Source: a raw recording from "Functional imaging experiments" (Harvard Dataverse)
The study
Two-photon imaging of one mushroom body output neuron type (MBON03, MBON04 or MBON22) in 27 tethered Drosophila, single- or group-housed (inferred from file labels), in five 5-min trials around the introduction of a second, freely moving fly. A fly's first, alone trial is its control.

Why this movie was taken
One recording of many, not chosen for what it shows. An adult female, single-housed (inferred from "iso"), is head-fixed on an air-supported ball; this is epoch 4 of 5, 1 h after a second fly entered, still together. MBON22 (MBON-calyx) neurites express GCaMP6s and tdTomato. Three panels show one field: top, green, GCaMP6s (calcium); middle, GCaMP6s dF/F, black (0 or less) through purple and orange to pale yellow (1 or more), F0 being each pixel's 20th percentile in this movie, with dim pixels damped; bottom, magenta, tdTomato, calcium-insensitive structural marker. Single plane, 0.386 µm/pixel, orientation unknown. 300 frames, 1.00 s apart, 0 to 300.6 s from scan start, each a mean of 8 raw frames. Rigidly aligned on tdTomato and smoothed; edges filled by reflection; contrast fixed per movie. Focal drift, deformation and bleaching are uncorrected, so changes shared with tdTomato may not be calcium. The authors excluded the first minute because scan onset appeared to affect fluorescence. No timed stimulus; walking and encounters are not shown.

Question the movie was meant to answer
Does GCaMP6s signal in MBON22 neurites change over the trial, when and where, and is any change independent of tdTomato?

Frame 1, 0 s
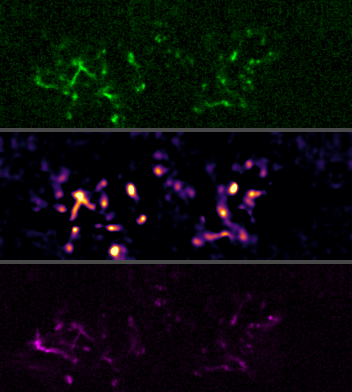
MBON22 is a mushroom body output neuron, described in other work as one cell per hemisphere with dendrites in the calyx and also in the pedunculus and lateral horn (PMC4273437). In the calyx, projection neurons deliver odour information to Kenyon cell dendrites, so MBON22 can sample activity near the mushroom body's input, whereas most MBONs read Kenyon cell axons in the lobes. Synaptic drive depolarizes its neurites, and calcium entering through receptors and voltage-gated channels brightens GCaMP6s, which takes about a second or more to decay. This trial asks whether that calcium varies in a fly that has shared the arena with another for an hour.

The optical plane cuts the arbor into short branches and puncta in two groups, possibly the two hemispheres, though a single plane cannot establish that.

The recording opens with strong dF/F: a forked branch and several isolated puncta reach values near 1 in both groups, while the outer neurite brightest in tdTomato shows almost none. dF/F compares each point of the image with its own low level in this movie, so it reports a neurite's calcium only if that neurite stays in place. The elevation could be widespread calcium at the start, but scan-onset fluorescence changes, later bleaching or a different focus from the rest of the trial could also produce it. One frame cannot separate these, so activity remains unproven.

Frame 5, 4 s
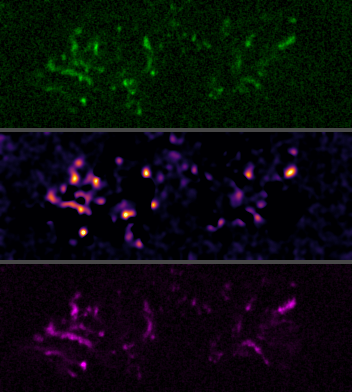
Between 2 and 4 s the fly's brain moves, bringing a different slice of MBON22's arbor into the optical plane. Up to 2 s the same neurites stay in view. At 3 s both markers look faint and doubled, as if branches from two positions were averaged together. By 4 s the forked branch has gone, while a thick oblique process has appeared at the outer edge of the other group, and both groups have shifted in the same direction. tdTomato, which ignores calcium, shows the same losses and gains, so the new dF/F spots mostly mark neurites arriving over pixels with a different baseline, not calcium entry. A body or head movement pushing on the brain is a likely cause, but behaviour is not shown.

Before the shift, the forked branch's GCaMP6s declines modestly with little tdTomato change; this could be falling calcium or a scan-onset effect. The opening elevation now looks less like widespread activity, since baseline may partly come from times when other tissue filled those pixels.

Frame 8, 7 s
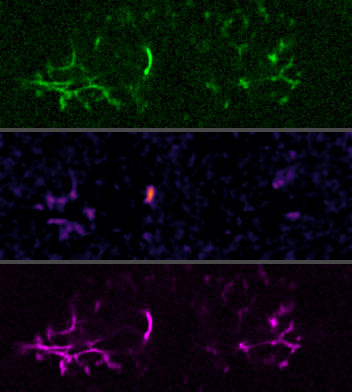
MBON22's arbor keeps moving through the optical plane until a more continuous part of each group comes into focus. Displacement therefore did not end at 4 s, as the last note might suggest. At 5 s scattered puncta remain; by 6 s branches join up in one group, and by 7 s both groups show main branches bearing short side twigs, while the thick oblique process has gone. The curved process between the groups sharpens and brightens in tdTomato as well as GCaMP6s, as expected when a neurite enters focus.

The widespread dF/F spots are replaced by a faint elevation at 7 s, although GCaMP6s outlines more neurite than before. The low dF/F suggests that this slice resembles the one setting much of the baseline, rather than that MBON22 suddenly fell silent. The curved process keeps a raised patch, but its parallel tdTomato gain leaves calcium unproven. Sustained shifting over seconds could reflect a slow postural or internal movement of the fly, or settling of the focus after scan onset.

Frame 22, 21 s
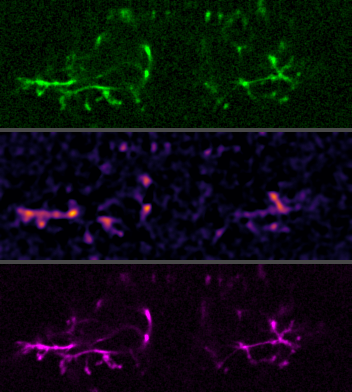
MBON22's arbor holds nearly still from 9 to 19 s, then tissue displacement brings another slice into the optical plane by 21 s. During the stable spell, GCaMP6s stays modestly above baseline along the main branches of both groups, with no clear transient. That could be steady resting calcium, but slow bleaching or the scan-onset effect would also put early frames above each pixel's low baseline.

At 21 s the ascending twig of the outer group largely leaves focus, the curved process breaks into two beads, and a thin arching neurite sharpens beside it. The other group's branches now meet in a cross. tdTomato shows these same changes, so geometry explains much of the patchy dF/F rise. The outer branch is less clear-cut: its GCaMP6s seems to gain more than its tdTomato, so calcium may have risen there as well. Whether that gain persists once the plane settles, or fades over seconds, would help separate the two.

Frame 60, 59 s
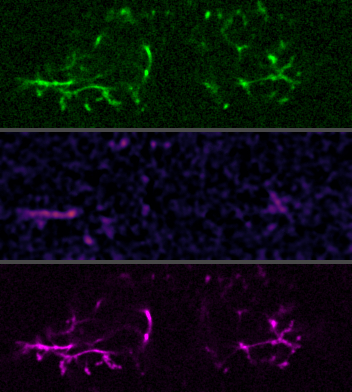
MBON22's calcium probably rises and falls in both groups here, on either side of another brief brain displacement. The outer branch's brightening at 21 s is gone by 27 s, but its tdTomato also falls by about a tenth, so refocusing made up much of that gain and calcium only a small part.

At 35 to 36 s the brain jumps to a displaced position and is back by 37 s. The curved process splits into beads, the arching neurite sharpens, and intense dF/F spots appear where neurites move over new positions. These spots mark tissue movement rather than calcium entry.

With the usual slice restored, GCaMP6s climbs to a peak at 40 to 41 s in the outer branch, nearby twigs, curved process and the other group's cross. It gains about a quarter relative to tdTomato and loses as much by 46 s. Bleaching cannot explain such a return. Shared depolarization, perhaps from calyx input or the fly's internal state, could lift both groups together, but its trigger is unknown.

At 53 to 56 s a weaker elevation returns, dips at 57 s and partly recovers by 59 s. It looks clearest in the outer branch, yet relative to tdTomato both groups change together. All of this falls within the minute the authors excluded.

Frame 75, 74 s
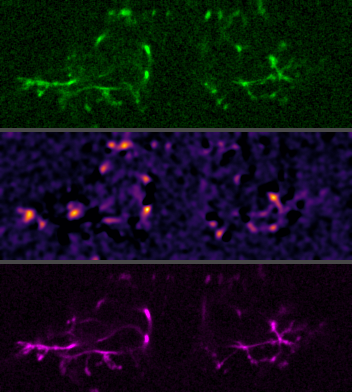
MBON22's calcium probably drops to a clear low at 65 to 68 s in both groups and recovers by 72 s; then the brain shifts again and a different slice of its arbor enters the plane. GCaMP6s is modest at 62 to 63 s, then falls relative to tdTomato by about 20% in the outer group and somewhat less in the other, while tdTomato along the branches hardly changes. These seconds lie beyond the excluded first minute, so scan onset is a less likely cause. A pause in ongoing synaptic drive would lower both groups together. The recovery from 69 s first shows at the outer branch's ends and a side twig, so slight displacement contributes to its pattern.

The much stronger dF/F spots at 74 s are mainly displacement. Many sit beside pixels that fell to baseline or below, as when neurites leave one position and occupy another, and tdTomato shows the curved process splitting into beads and the arching neurite reappearing. This slice closely matches the one at 35 s and resembles the one at 21 s, suggesting the tissue revisits a similar position, perhaps during a repeated posture or movement. The glow between neurites rises in both channels, so it is not a calcium signal.

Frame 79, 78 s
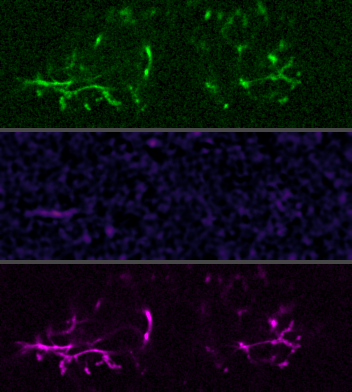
The brain holds its displaced position until 76 s, then returns within about a second, bringing MBON22's usual slice back into the plane. tdTomato shows the ascending twig and short side twigs returning while the arching neurite fades, and by 78 s the curved process is nearly continuous again. This hold and quick return suggests a sustained posture or internal movement being released, rather than slow focal drift, though behaviour is not shown.

The dF/F spots keep nearly the same places from 74 to 76 s and vanish with the return, which strengthens the case for displacement. A large calcium rise across the arbor would probably have left a fading GCaMP6s tail. Instead, GCaMP6s relative to tdTomato shows no rise during the shift and drifts slightly down by 78 s.

The outer branch keeps a weak dF/F elevation along its length at 77 and 78 s. Its tdTomato is also about a tenth above its typical level in this movie, so better focus or less bleaching, rather than local calcium, probably explains why this branch alone stands out.

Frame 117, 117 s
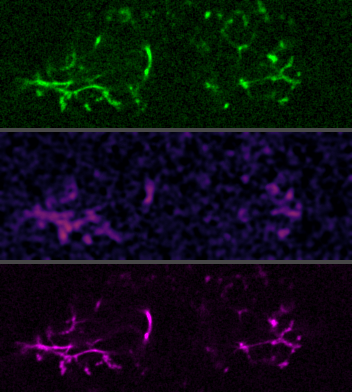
MBON22's calcium probably rises twice across the visible arbor, with lows between, rather than in one sustained step. After a mild gain in both groups at 81 to 85 s, GCaMP6s falls to a low at 93 to 95 s. It then climbs to a broad rise at 100 to 106 s, strongest near 102 s, gaining about 40 to 50% relative to tdTomato in the outer group and about 30% in the other. It is low again at 111 s and nearly as high at 116 to 117 s.

The 102 and 117 s frames show much the same slice as 78 s. The branches gain GCaMP6s without matching tdTomato gains, so neither bleaching nor tissue replacement readily explains the rises. Single-second displacements at 89, 100 and 111 s bead the curved process and probably add the spots at branch ends and isolated puncta.

Both groups rise and fall within the same second. Shared drive, perhaps calyx input or a change in internal state, would do this; so would depolarization spreading through one cell, if both groups belong to it. The link to the other fly remains unknown.

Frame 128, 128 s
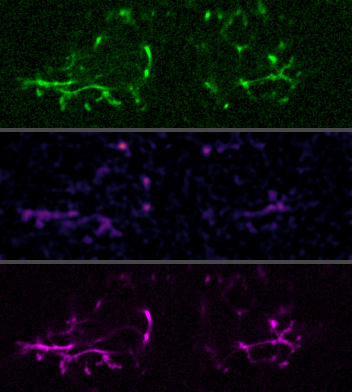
MBON22's calcium probably dips, recovers and then subsides over these 11 s, while small brain movements alter which neurites are sharply in focus. The broad elevation at 117 s largely drains by 119 s with the branches still present in tdTomato, a fall fast enough to suggest that the drive ended abruptly. By 121 s GCaMP6s is high again along the outer branch and, more weakly, in the other group; it stays raised through 124 s, then weakens by 126 to 128 s.

At 121, 124 and 128 s the curved process shows two dF/F beads rather than a filled middle, so these frames probably sample a similar, slightly displaced slice. Among them, the outer branch is clearly weaker at 128 s, without a matching tdTomato loss, which favours falling calcium there. The surrounding dF/F background also darkens, so a shared fluorescence drop may contribute. The beads and distant puncta that persist at 128 s are better explained by displacement, since tdTomato shows the arching neurite emerging and the ascending twig fading.

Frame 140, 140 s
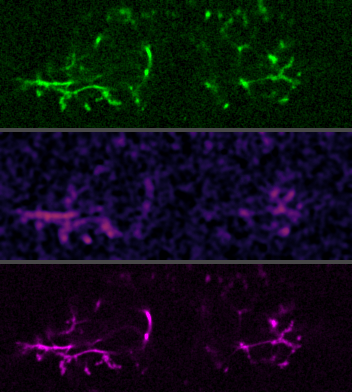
MBON22's calcium probably falls to its low level by 131 to 135 s, then rises again in both groups, slowly at first and steeply between 138 and 140 s. The brain makes one more single-second displacement at about 131 s, beading the curved process and leaving scattered dF/F spots, and the usual slice is back by 132 s. On either side of it the branches are quiet: the outer branch's GCaMP6s is barely above baseline at 134 s, although tdTomato still outlines it. By 140 s the outer branch, nearby twigs and the other group's cross have gained about 25 to 40% relative to tdTomato. This repeated rise from quiet again suggests drive shared by both groups.

dF/F also rises between neurites at 140 s, but the tdTomato channel brightens there by a similar proportion, so this part is light common to both detectors rather than calcium. The gain on the branches remains when that glow is discounted. The bright curved process rises less than the outer branch, as a thick neurite with sparser calcium entry might. The ascending twig sharpens by 140 s, leaving its gain less certain.

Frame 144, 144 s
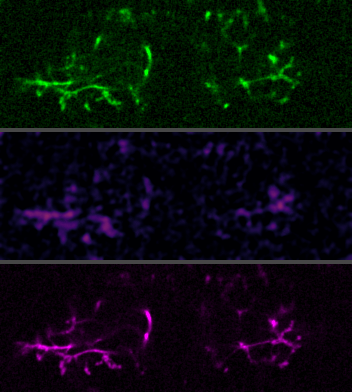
MBON22 probably holds raised calcium in both groups through these 4 s. With the glow between neurites discounted, GCaMP6s relative to tdTomato stays near its 140 s level, apart from a small one-second dip at 143 s that is recovered at 144 s. The other group's cross follows the same course, while tdTomato keeps nearly the same branches at similar brightness.

The field between neurites behaves differently: its dF/F is high at 140 to 141 s, then falls steadily to near baseline by 144 s, and the tdTomato channel dims there in parallel. Out-of-focus fluorescence or stray light reaching both detectors could do this; calcium could not. Much of the apparent fall from the 140 to 141 s peak is therefore the loss of this glow, and the elevation left on the branches cannot be explained by it. Continuing synaptic drive, or slow calcium clearance and indicator decay, could sustain it. The two spots on the curved process at 142 to 143 s may reflect slight displacement.

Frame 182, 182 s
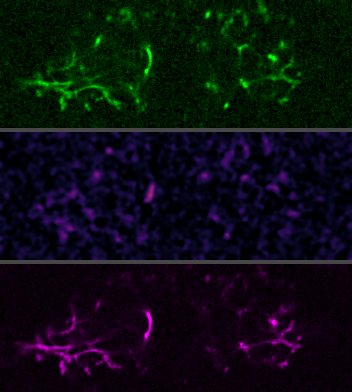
MBON22's calcium probably keeps waxing and waning in both groups, with one peak as strong as that at 140 s. The elevation held at 144 s lasts until about 147 s and has drained by 149 to 153 s, so it was not a lasting step. After a faint gain at 154 to 156 s, both groups rise sharply at 161 to 162 s, the outer branch most, and are already falling at 163 s. A deep low follows at 168 s, before GCaMP6s climbs again to 179 to 180 s. tdTomato keeps nearly the same branches at similar brightness through the 161 s peak and the 168 s low, so bleaching or displacement alone cannot readily explain them. Intermittent shared drive remains the likeliest cause; the swings last several seconds but follow no clear rhythm.

At 182 s the outer branch looks low again, but its tdTomato drops by about 15% in the same second while the curved process's middle fills in. A small displacement therefore explains most of that loss, and the hot spot on the curved process; GCaMP6s relative to tdTomato has only eased. The raised dF/F between neurites from 178 s is shared with the tdTomato channel and is not calcium.

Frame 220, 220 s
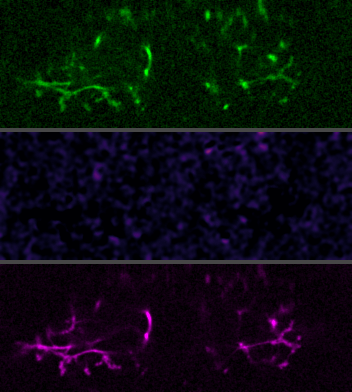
MBON22's calcium probably continues to rise and fall in both groups, with lows at about 186, 201 to 203 and 220 s and rises near 191 and 210 to 214 s. The rise near 191 s is weak and short. The weak dF/F along the outer branch at 188 and 195 s is not a gain relative to tdTomato. Both groups are clearly low at 201 to 203 s, then GCaMP6s lifts across the outer group's branches and lower twigs at 210 s and, after a one- to two-second dip, again at 213 to 214 s, with a smaller gain in the other group. By 220 s the outer branch sits at or below its baseline although tdTomato still outlines it.

The 214 s rise is reasonably convincing as calcium, because it persists when GCaMP6s is compared with tdTomato in the same branches. The hot spot on the curved process is less secure, as its middle fills in with tdTomato near 210 s, so a small displacement adds to it. A glow common to both channels lies over the field for most of this interval and makes the neurites stand out less in dF/F, which can make the cell look quieter than it is. Bleaching could help lower the quiet level late in the trial, but cannot produce the returns.

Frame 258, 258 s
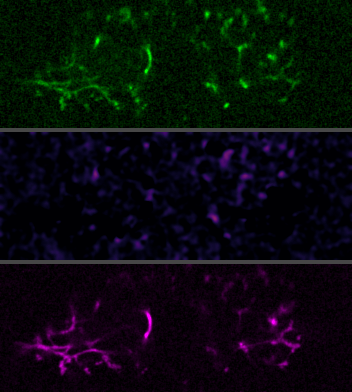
MBON22's calcium probably rises twice more in both groups, near 228 and 242 to 244 s, before sinking into a deeper quiet by 256 to 258 s. From a low at 222 s, GCaMP6s lifts along the outer group's branches and lower twigs at 227 to 229 s, with a smaller gain in the other group. It sags at 237 s and rises again at 242 to 244 s in the outer branch, twigs and the other group's cross, about as strongly relative to tdTomato as at 214 s, then drops within two seconds. At 244 s the curved process is beaded, so slight displacement sharpens the outer branch there, but the rise had begun before it. The swings of the two groups together again favour shared drive, or one cell's depolarization if both belong to it.

By 258 s the outer branch and the other group's cross are dimmer in GCaMP6s than at 220 s, and their dF/F is at or below baseline. tdTomato still outlines the outer branch, and several isolated puncta stay bright in GCaMP6s, so uniform bleaching is an incomplete explanation and falling calcium probably contributes. tdTomato also shows the cross's connecting process thinning and the curved process's middle filling in at 252 to 258 s, so a small displacement adds to the scattered spots.

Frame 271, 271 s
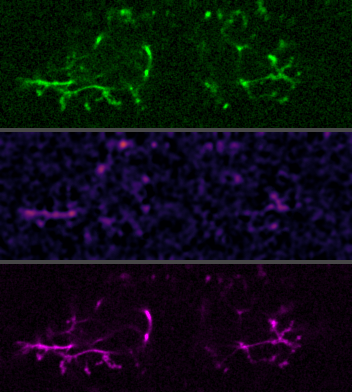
MBON22 probably emerges from its quiet spell with a calcium rise that begins around 267 s in the outer group, before brain displacement complicates the picture. Both groups stay near or below baseline at 260 to 262 s, and 265 s adds only isolated puncta. At 267 s GCaMP6s lifts where the outer group's branches join, in a lower twig and beside the ascending twig; by 269 s this spreads along the branches, with a weaker gain in the other group. tdTomato keeps largely the same branches without a matching gain, so renewed synaptic drive is plausible, and the recovery argues against bleaching as the main cause of the preceding low.

By 271 s the arching neurite has sharpened, the ascending twig has faded and the curved process is beaded in tdTomato, marking another displaced slice. The straight, strong elevation of the outer branch therefore probably mixes calcium with refocusing, as may the other group's cross. dF/F also rises between neurites at 269 to 271 s, so a diffuse signal contributes.

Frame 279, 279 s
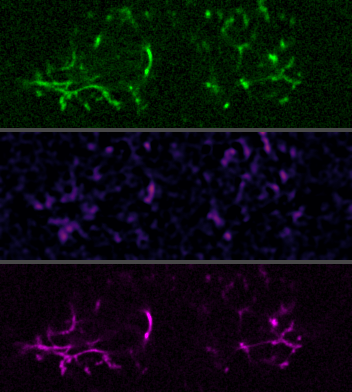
MBON22's calcium probably falls to a deep low at 273 to 274 s in both groups, then rises again from 276 s and stays up at 278 to 279 s. The outer branch's strong elevation at 271 s is gone one second later, faster than GCaMP6s decay alone would readily allow. As the branch also looks less sharp in tdTomato, refocusing contributed much of that peak. The fall then continues through 273 to 274 s in all the branches, leaving GCaMP6s at or below baseline along the outer group and the other group's cross although tdTomato still outlines both, so the cell is probably quiet there.

At 278 to 279 s the junction of the outer branches and a lower twig brighten most in dF/F, while dF/F between neurites stays modest. The outer branch and the cross look less changed, but relative to tdTomato they too have climbed by at least a third from the low. Shared drive, or depolarization spreading through one cell, therefore fits better than entry at the junction alone. The curved process's hot spot recurs with its middle filled in, so displacement adds to that spot.

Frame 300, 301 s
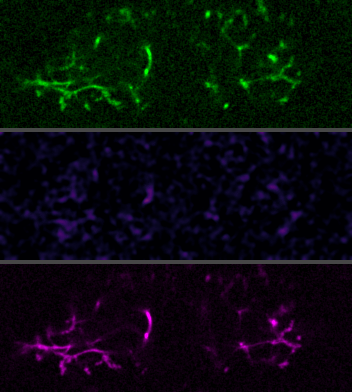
MBON22 probably ends the trial with two more calcium rises, a brief one at 286 to 288 s and then the strongest and longest of the trial at 292 to 297 s. The gain at 279 s lasts to about 281 s, and GCaMP6s falls to or below baseline in both groups by 284 s. It rises at 286 to 287 s along the outer group's branches and lower twig, eases only partly at 289 to 290 s, then fills the outer branches and twigs and lifts the other group's branches. At the 296 s peak, GCaMP6s relative to tdTomato is about 75% above the 284 s low in the outer group and more than 50% above it in the other. It declines through 298 s and is most of the way down at 301 s. tdTomato keeps nearly the same branches at similar brightness, and dF/F between neurites stays low, so displacement, bleaching or diffuse signal explains this poorly. Intermittent drive shared by both groups fits best.

The branch junction and lower twig are brightest in dF/F, but relative to tdTomato they do not rise ahead of the other branches. The outer branch lags in dF/F mainly because its tdTomato has faded by about 30% since the first minute, so it starts from further below its baseline. The curved process follows the branches with smaller swings, so its signal is partly calcium. MBON22's late quiet was therefore not a lasting loss of activity, but whether encounters or walking drive these rises cannot be judged here.

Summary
MBON22 is described in other work as having dendrites in the calyx, the mushroom body's input region, and in the pedunculus and lateral horn (PMC4273437); synaptic depolarization should admit calcium and brighten GCaMP6s. Here, brain movement dominates the first 7 s, replacing one slice of the arbor with another, so the strong opening dF/F cannot be read as activity. A fairly constant slice then shows repeated, probably calcium-based swings lasting several seconds and involving both neurite groups together. The clearest rises are at 40 to 41, 100 to 106, 116 to 117, 121 to 126, 140 to 147, 161, 179 to 180, 210 to 214, 228, 242 to 244, 269, 278 to 281 and 286 to 288 s, ending with the strongest at 292 to 297 s. Lows fall between them, notably at 65 to 68, 93 to 95, 168, 220 to 222, 256 to 264 and 273 to 274 s, while tdTomato still outlines the branches. Displacements at 21, 35 to 36 and 73 to 76 s, and briefer ones later, produce misleading dF/F spots. A glow between neurites, as at 140 s, occurs in both channels and is not calcium. Intermittent drive shared by both groups is the likeliest explanation, but its source is unseen.

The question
Largely answered for this trial. GCaMP6s changes throughout, and most swings remain after comparison with tdTomato in the same branches and removal of the glow. The best evidence is the 102 s rise after the 93 s low, 140 s against 133 s, 161 against 168 s, and the 284 to 301 s sequence. The two groups are almost perfectly correlated, the outer group swinging somewhat more. A change in detector sensitivity is unlikely, because isolated puncta stay steady while the branches swing. tdTomato fades by about 13% overall between 60 to 90 s and the end, so bleaching and slow focal drift bias late dF/F downward. Frames at 0 to 7, 35 to 36, 73 to 76 and 271 s show much displacement. The same fly's alone trial has swings at least as large (standard deviation about 15% in the outer group, against 12% here), so the other fly is not needed to produce them. They are larger when the second fly has just entered (27%) and smaller at 2 h (7%), but one fly cannot link that to company.

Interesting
1. Both groups, and all the branches, rise and fall within the same second. They could be one cell's dendrites sharing a depolarization (another MBON type is modelled as electrotonically compact, PMC10069864) or two cells with common input. The apparent independence and lead of single branches mostly reflect uneven tdTomato fading and focus. The curved process swings about 40% as much as the dendrites. Synchrony is certain, its cause is not; single-cell labelling with fast volumetric imaging would test it.

2. Several puncta and thin neurites away from the main branches are about three times brighter in GCaMP6s relative to tdTomato than the main branches, and do not follow their swings. They probably belong to other labelled cells, or reflect a different reporter balance or autofluorescence, rather than active MBON22 dendrite. The mismatch is clear, its cause uncertain. Single-cell labelling and a calcium-insensitive GFP control would separate these.

3. The brain repeatedly visits similar displaced positions (21, 35 to 36, 73 to 76 s, and for about a second at 100, 111 and 131 s), once holding for about 4 s and returning within about one. The 35 and 75 s slices are nearly identical. This could reflect a repeated posture or internal muscle action. Repetition is convincing, its cause a guess. Synchronized body video and volumetric tdTomato imaging would test it.

